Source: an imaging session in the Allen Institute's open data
# A motor cortex neuron that faded while the rewards kept coming

One neuron in a mouse's motor cortex was given control of a water spout. Such a neuron usually becomes more active within minutes. This one ended up doing the opposite: over 40 minutes its response around the time of reward fell by nearly three quarters, yet the spout arrived on 90% of early trials and 98% of late ones. The spout, it turned out, would mostly have arrived anyway.

The session therefore shows what a patch of motor cortex does when very little is asked of it. Twelve of 20 cells became active as the mouse went for the spout. Three others fell quiet and then rebounded for several seconds. This two-step pattern was already running before the task began. What changed with time was the run-up: activity that came ahead of the water shrank sharply, while activity during drinking survived in some cells and withered in others.

## The circuit and the experiment

Layer 2/3 of motor cortex is a recurrently connected network that combines sensory and frontal input and feeds the deeper output neurons. Its cells can be trained individually. In published work with this task, mice roughly doubled the activity of a chosen neuron within 40 trials, while most neighbours changed little (Daie and colleagues, bioRxiv 2026, PMC12991118).

Here, two-photon calcium imaging followed 21 hand-picked cells 150 µm deep in the primary motor cortex of a five-month-old male mouse, six days into water restriction. One cell drifted out of view, leaving 20. The mouse carried a Cas9 transgene, but the records name no gene edit, calcium indicator, cell type or earlier training.

After 103 seconds of recording without a task, trials began. A tone sounded, and the spout advanced at a speed set by how far the fluorescence of one cell, the conditioned neuron, exceeded a threshold. If the spout covered 7 mm within 10 seconds, a lick in the next 2 seconds released water. The spout withdrew after a pause of at least 3 seconds and, following a success, only once the neuron was briefly quiet. The spout's command signal followed the conditioned neuron frame by frame, which confirms both the cell's identity and the timing.

The mouse completed 225 trials, though only 15 of the last 25 were rewarded. Part of the field darkened in those final minutes, so the numbers below come from the first 200 unless noted. "Early" means trials 1–50 and "late" means trials 151–200. Responses are percentage changes from a cell's baseline, its fluorescence while the mouse waited for the spout; comparisons of early with late are scaled to the early baseline. A "burst" is a calcium transient well above the noise, probably several spikes.

## 1. The neuron's bursts were hardly needed

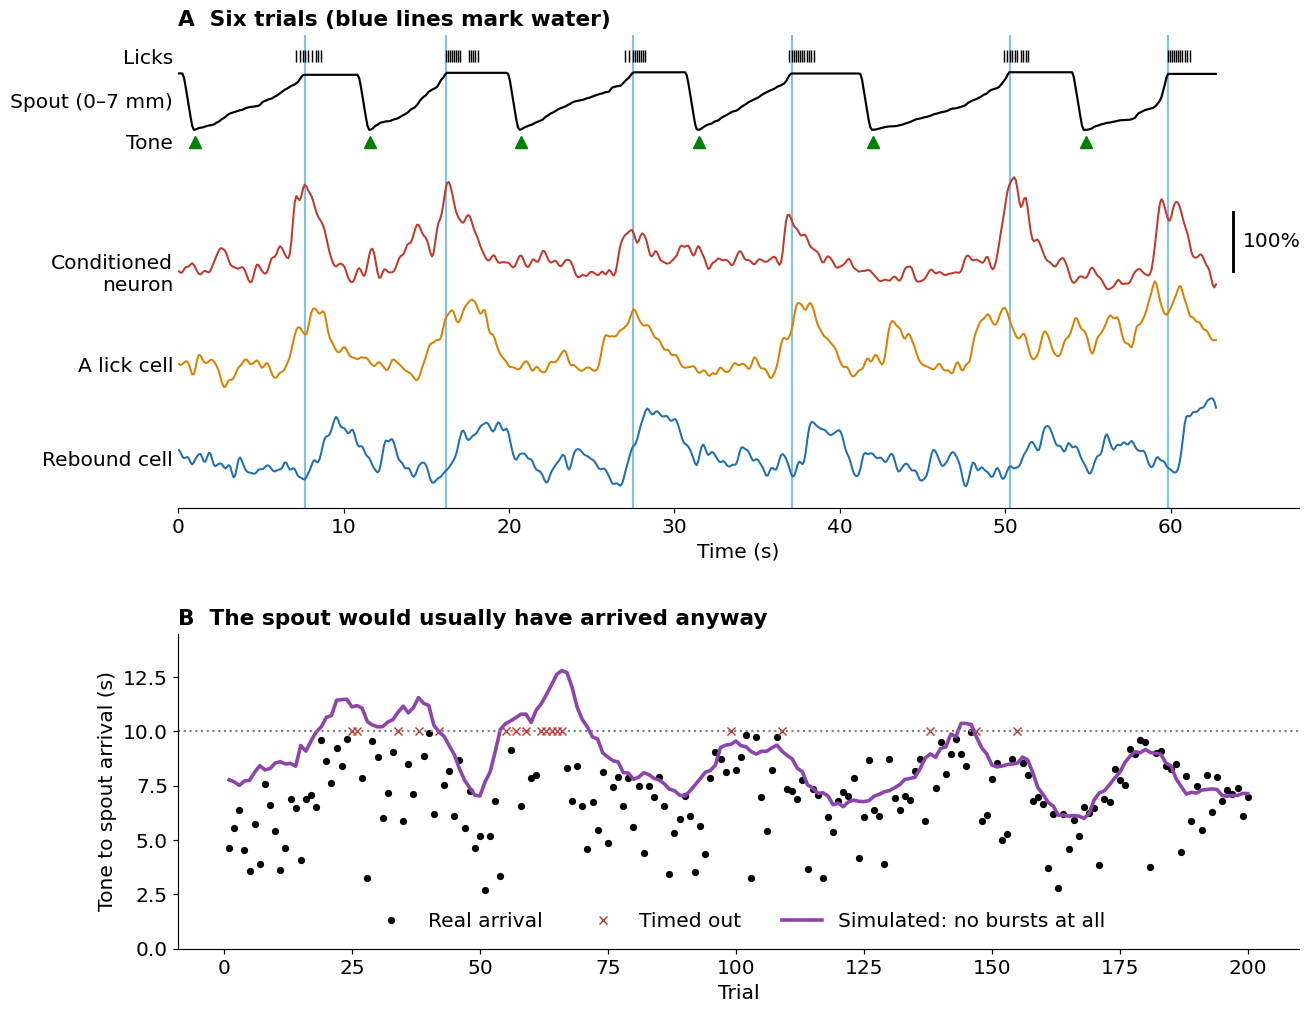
The spout arrived on 182 of 200 trials, after a median of 7.0 seconds. The mouse got water on 178, including 90% of early trials and 94% of late ones. In the published experiments, bursts just before reward supplied most of the movement. Here the spout crept, and the last second supplied only 18% of the journey.

The reason is that the threshold usually lay below the neuron's resting brightness. That resting glow, together with measurement noise and a small electronic offset, accounted for about 84% of the spout's travel. A simulated neuron with the same resting level and no bursts at all would have brought the spout on 78% of trials. With a more cautious estimate of the resting level, the figures are 76% of travel and 62% of trials. Slow swings in resting brightness explain much of the waxing and waning in performance (panel B).

Bursts did help at first. The burstless neuron would have brought the spout on 56% of early trials, against the real 90%. By the late trials it would have done so every time, because the cell had brightened by 18%. That brightening is unlikely to be learned steady firing, since it only restored the level the cell had before the task. All 20 cells brightened, by a median of 64%, and the conditioned neuron brightened least. A slow optical change is the likelier cause.

A reward can select one neuron's activity only if more activity brings a better outcome. By the late trials, a burst could bring the water a little sooner but seldom decided whether it came.

## 2. Most cells follow the act of going for the spout

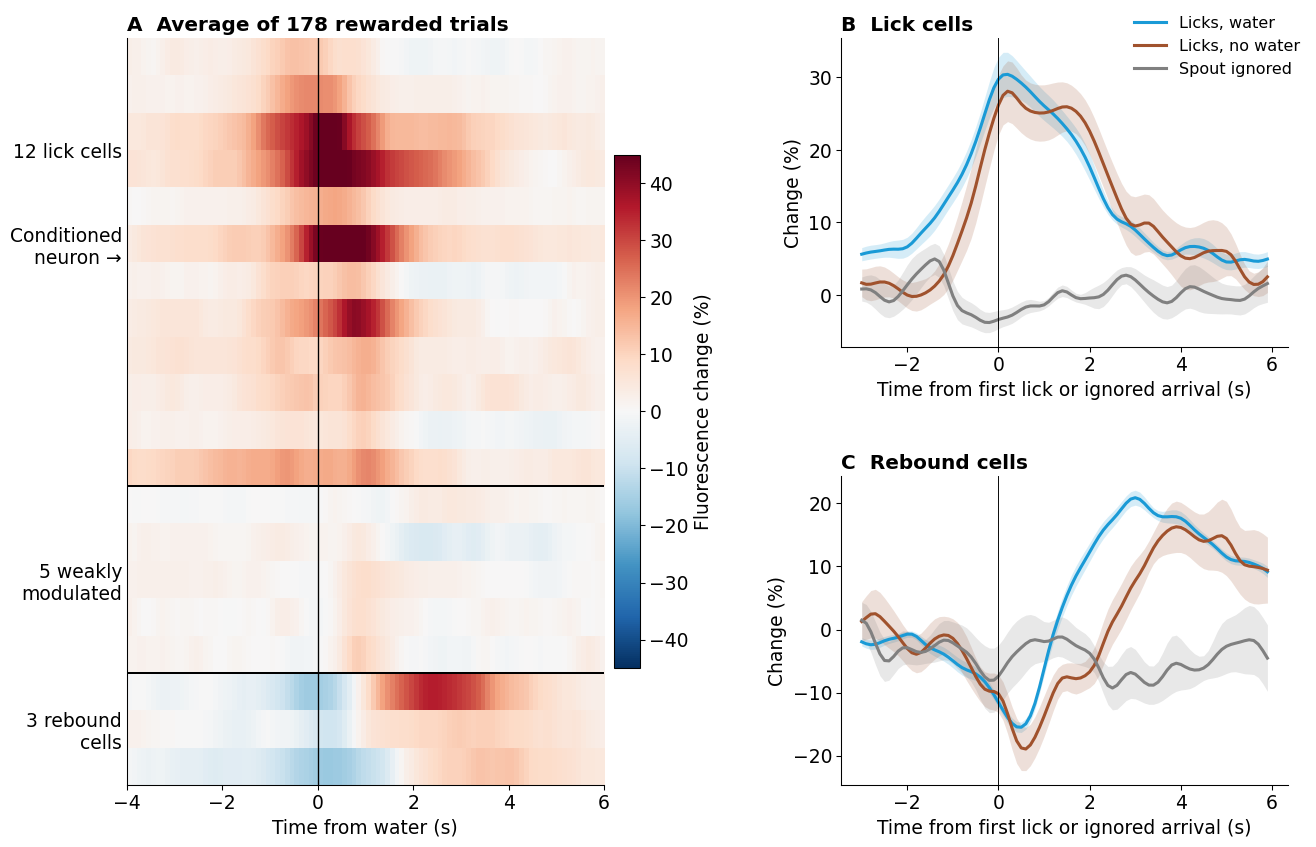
Twelve cells, including the conditioned neuron, rose around the time of water, beyond what randomly shifted timing produces. Their average peaks ranged from 11% to 53%. I call them lick cells for short. They reached half their peak 0.2 to 1.6 seconds before the tongue first touched the spout. The conditioned neuron was among the last to rise, and it peaked half a second after the water, when it could no longer move anything.

The tone drew only a flicker, about 4% for a fifth of a second. It was significant in seven cells and so widespread that it may come from surrounding axons or a twitch of the animal.

Two kinds of failed trial show what drives the lick cells. On 12 trials the spout stalled just short and the mouse licked it without getting water. The cells responded about as strongly as on neighbouring rewarded trials, 26% against 29%. On seven others, three of them just after trial 200, the spout arrived and the mouse ignored it for at least 2 seconds. The cells stayed flat, at −3% against +11% on neighbouring rewarded trials (p = 0.016). Water was not necessary, and an arriving spout was not sufficient.

The brain shifted sideways by 3 to 4 µm during licking, which could mimic a response. However, the pattern persisted at moments when the shift was under 2 µm, with the conditioned neuron at 40% against 47% otherwise. Movement in depth was measured too poorly to exclude, and the weakest responses may include light from surrounding axons and dendrites.

The probable source is a shared motor drive, or the sensory feedback it produces. Movement-related activity is widespread in the mouse brain and strongest in motor regions (Nature Neuroscience 2025, PMC12779545). Only tongue contacts were available here, so the relevant movement could equally be a reach of the tongue that missed, a forelimb push or a change of posture.

## 3. Three cells fall quiet and then rebound

Three cells did the reverse. They dipped by 9–17% around the time of water, which suggests that they fire steadily while the mouse waits. Movement may add to the dips, which were about half as deep when the brain was nearly still. The cells then overshot, peaking 2.4, 2.9 and 3.9 seconds after the water. The strongest reached 35% and was above its waiting level on 97% of rewarded trials. By then the brain had largely returned to its resting position.

This looks like a reward signal, but the rebound also followed dry licking. Without water the cells simply stayed suppressed for longer, recovering about 1.0 second later (95% interval 0.5–1.8 seconds; panel C above).

Nor did the cells simply mark the last lick. Between the shortest and longest drinking bouts, the end of licking moved from 0.5 to 2.8 seconds after the water, yet their recovery moved only from 1.1 to 1.4 seconds. My reading is that they are held down while the mouse strives for the spout and released once it gets the water or gives up.

Inhibition recruited by the lick cells could produce the dip. A simple cellular rebound from that inhibition fits less well, because in the strongest cell deeper dips were not followed by larger overshoots (r = −0.01), although single dips are noisy. A separate, delayed excitatory input is my guess. The cells could be interneurons or pyramidal cells; nothing here tells them apart.

Their activity lasts until about the next tone, which typically came 4 to 5 seconds after the water. In published work, neurons active before the trial were the ones whose connections changed most with learning. These three show that a cell can be active before one trial because it is still finishing the previous one.

## 4. The two-step pattern was there before the task

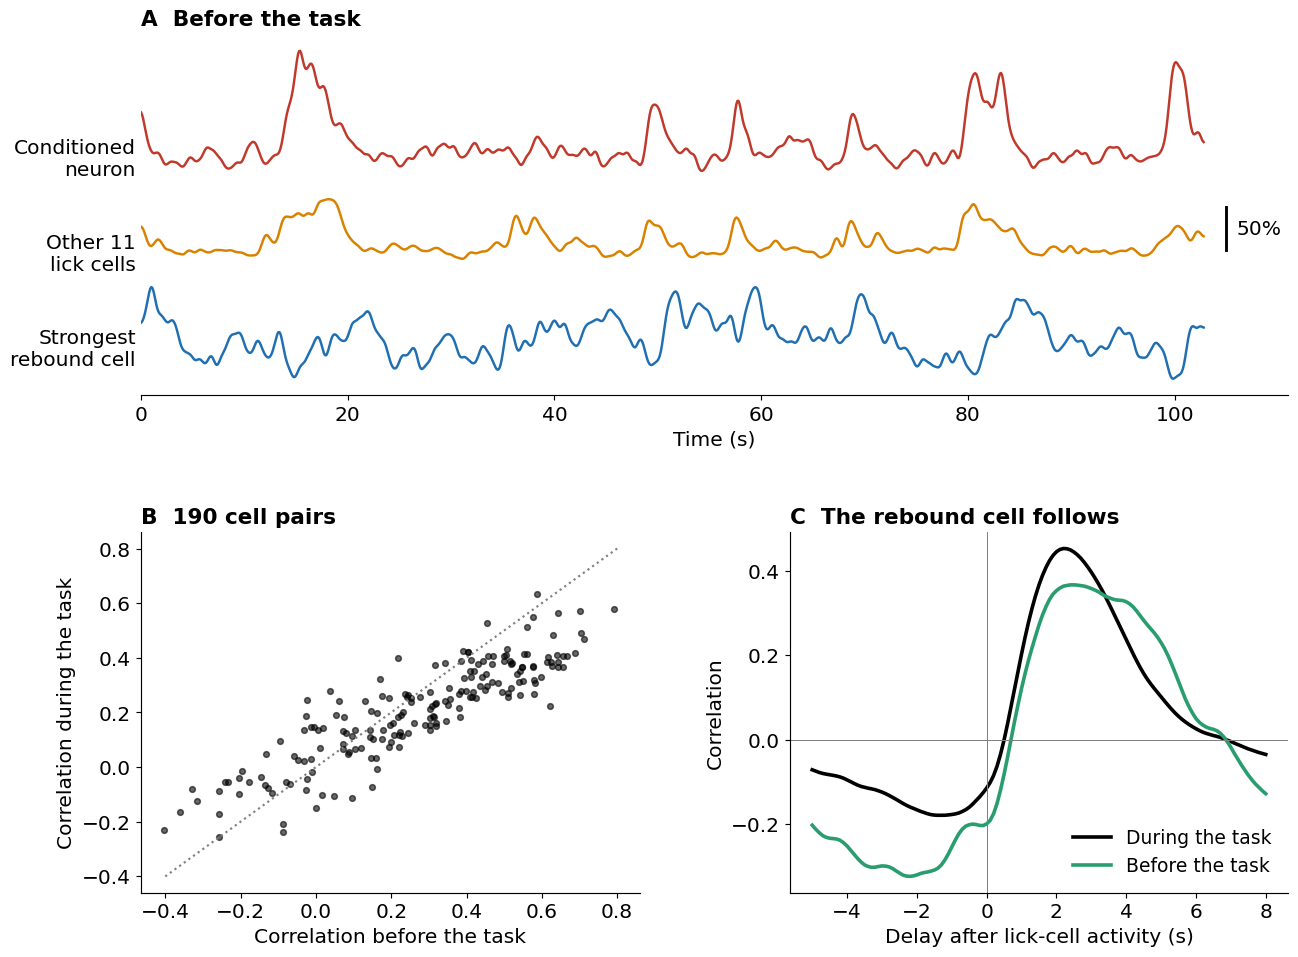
In the 103 seconds before the task, the future lick cells burst together seven times. The conditioned neuron was already one of them. Its correlation with the other eleven was 0.73 before the task and 0.49 during it.

The whole web of relationships carried over. Across 190 cell pairs, correlations before the task predicted correlations during it with r = 0.88. None of 5,000 shuffles of cell identity exceeded 0.63.

The order of events carried over too. The strongest rebound cell followed the lick cells with a best delay of 2.5 seconds before the task and 2.2 seconds during it. The dip-and-rebound relationship measured in the task predicted all three rebound cells in the earlier recording (r = 0.43–0.53), better than any time-shifted control.

The task thus appears to trigger a sequence that the circuit already produces. Motor cortex is known to keep its correlation structure through rapid learning, and here that stability extends to a sequence lasting seconds. Fixed local wiring could explain it. So could the mouse making similar movements in both periods. Its behaviour before the task was not logged, but during the spontaneous bursts the brain shifted by about 1.7 µm in the same direction as during licking, which suggests that the mouse was moving then too.

## 5. The conditioned neuron faded while some neighbours held up better

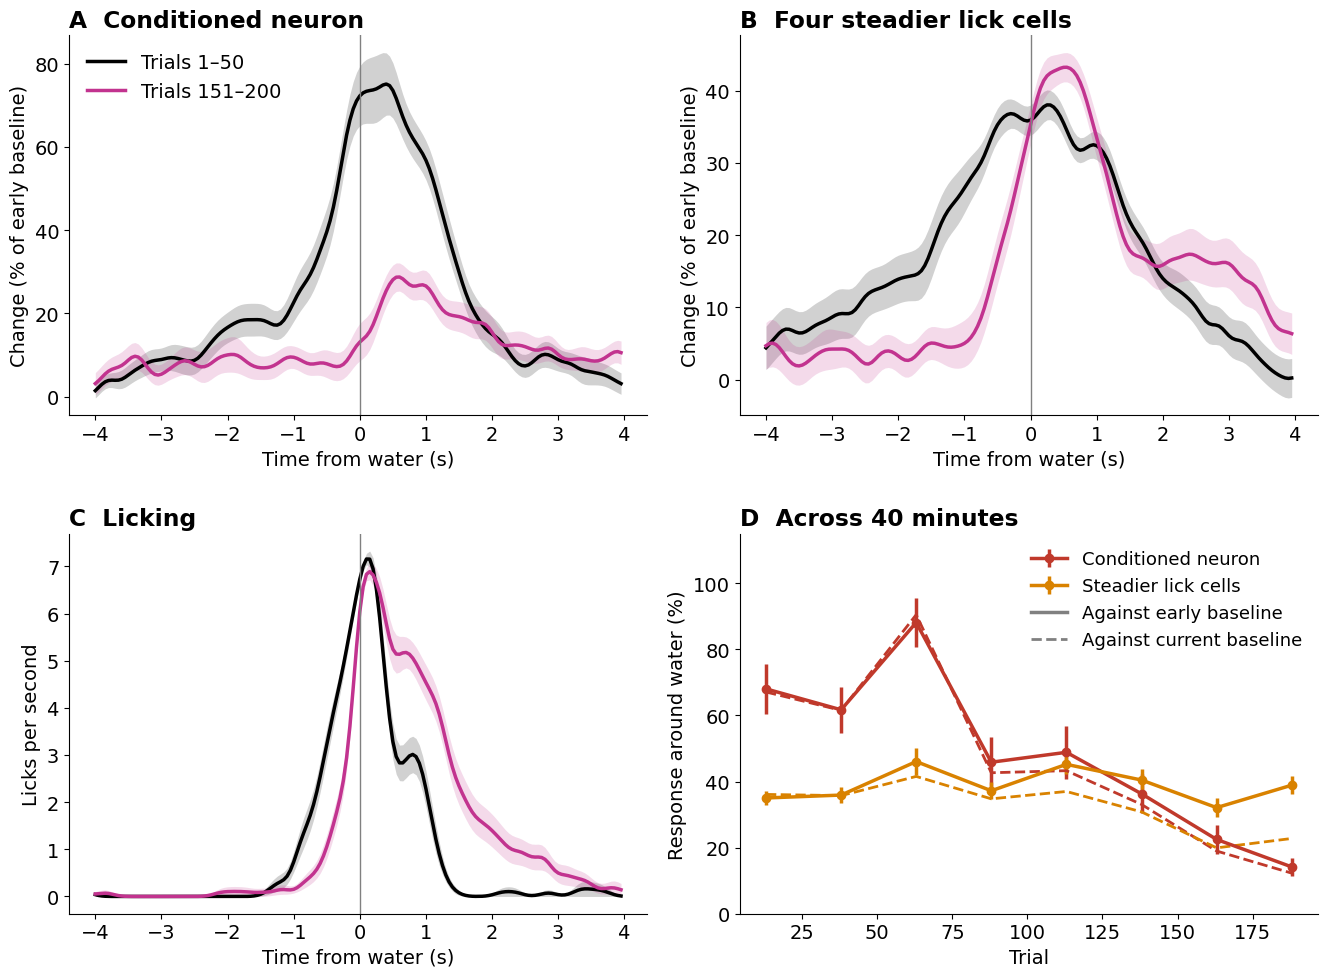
The conditioned neuron's response, from half a second before water to one second after, fell from 66% early to 18% late. It was strongest in trials 51–75, at nearly 90%, and declined from then on. The cell burst on 87% of early rewarded trials and 34% of late ones. In the second before water, when activity could still speed the spout, its response fell from 43% to 8%.

The mouse was not licking less overall: it made 9.0 licks per rewarded trial early and 11.4 late, although licks ahead of the water fell from 3.0 to 1.2. Nor did every cell fade alike. Four of the strongest lick cells, singled out afterwards for their steadiness, averaged 37% early and 36% late. Measured against their brighter late baseline, they too fell, to 21%, but that is a loss of two fifths against the conditioned neuron's three quarters (panel D). Four other lick cells declined significantly, one from 28% to 6%, though only two did so beyond a dimming shared across the field.

Some of the fall may be optical. The field slid about 13 µm, and the neuron's five largest bursts were 37% smaller late than early. The shared dimming, seen in weakly modulated cells during licking, was worth about 7 percentage points against this neuron's loss of 48. On the other hand, just after trial 200 the neuron produced a burst as large as its biggest early ones typically were, so it was still visible and still capable.

The lick cells may therefore be of two kinds. Some accompany almost every drink, while others, including the conditioned neuron, accompany something that wanes, perhaps the vigour of the approach. The neuron's decline came as its bursts ceased to matter, but one session cannot show that this was the cause.

## 6. The circuit largely stopped running ahead of the water

The most uniform change was in timing. From 2 to 0.5 seconds before water, all 12 lick cells were less active late than early, ten of them significantly. Their average fell from 18% to 4%. Weakly modulated cells dimmed in this window too, and without that shared signal the fall is about half as large, from 13% to 6%. Even the four steadier cells lost their run-up: they reached half their peak 1.4 seconds before water early and only 0.3 seconds before it late (panel B above).

The mouse changed in step. Early on, its tongue met the spout about 1 mm before the end of its travel. Late, it waited until only 0.2 mm remained. Among neighbouring trials, too, a stronger run-up in the other eleven lick cells went with contact at a greater distance (r = 0.47). Later contact does not explain the whole shift, since the steadier cells' lead over the first contact also shrank, from 0.9 seconds to none.

In other work, widespread cortical activity before a rewarded lick was largely tied to anticipatory movements (Neuron 2021, PMC8285666). The run-up here is probably of that kind, reflecting eager attempts to reach a spout that is not yet there. The mouse may have learned that waiting works equally well, or it may have grown less thirsty or more tired. Waning motivation has some support, since all nine arrivals that it failed to collect in the full session came after trial 130.

## 7. Some cells join nearly every drink, others burst rarely but strongly

Cells produced between 0.3 and 7.2 detectable bursts a minute. The four steadier lick cells each rose above their waiting level on 92–99% of rewarded trials, far enough to count as a burst on 53–74%. Three sparse lick cells burst on only 13–16%, but their bursts were large and brief, typically 80–90% in size and 0.6–0.8 seconds wide. A small average response can thus hide rare, strong participation. A common input acting on cells that sit at different distances from spike threshold would give this result.

The conditioned neuron produced 220 bursts, 5.4 a minute, typically 78% in size and one second wide. Of these, 65% peaked after the spout had stopped, in a period that made up 40% of the time. Many still helped, because a burst can finish the spout's journey before its calcium peaks. Early on, 71% of bursts reached half their height while the spout was still moving; late, only 35% did.

The cell was not wholly bound to its group. Twenty-seven of its bursts came more than 2 seconds from any tongue contact. They were smaller, about 53%, and the other lick cells rose by only 5%, against 23% during its remaining bursts. The neuron therefore had some independent activity on which learning could have worked.

## 8. Failure left no detectable trace

A circuit that corrects errors might push harder after a failure. After 21 unrewarded trials, the conditioned neuron's activity in the first 3 seconds of the next trial was 6%, against 5% after rewarded ones. The spout came no sooner, and no cell's next licking response changed significantly. With so few failures, small effects would be missed.

There was little adaptation over seconds either. Once the slow trend was set aside, one response barely predicted the next in any cell (correlations within ±0.2). The other lick cells peaked at similar levels after short, medium and long waits: 19%, 16% and 17%.

The task was also made harder three times, cutting the spout's sensitivity by a quarter in all, and the neuron's activity did not rise to compensate. The 14 trials after each cut were 1.6 to 2.4 seconds slower than the previous 14, but each cut followed an unusually fast run and itself explains only about 0.6 seconds. The clear changes in this circuit took tens of minutes, as expected of a shift in motivation or strategy, though also of optical drift.

## What this adds

In this one mouse, a small, hand-picked sample of upper motor cortex ran the same sequence before and during the task: a group of cells fired together, and a few others paused and then rebounded. The timing and strength of the first step changed considerably within 40 minutes, while the strongest rebound persisted.

My guess is that the mouse treated the task as waiting for water, and that the conditioned neuron belonged to an effortful approach which the animal gradually dropped. If so, keeping the threshold above the cell's resting brightness should preserve or strengthen its bursts at the same level of thirst. Here, a spout that arrived on 98% of late trials said almost nothing about what the neuron had learned.

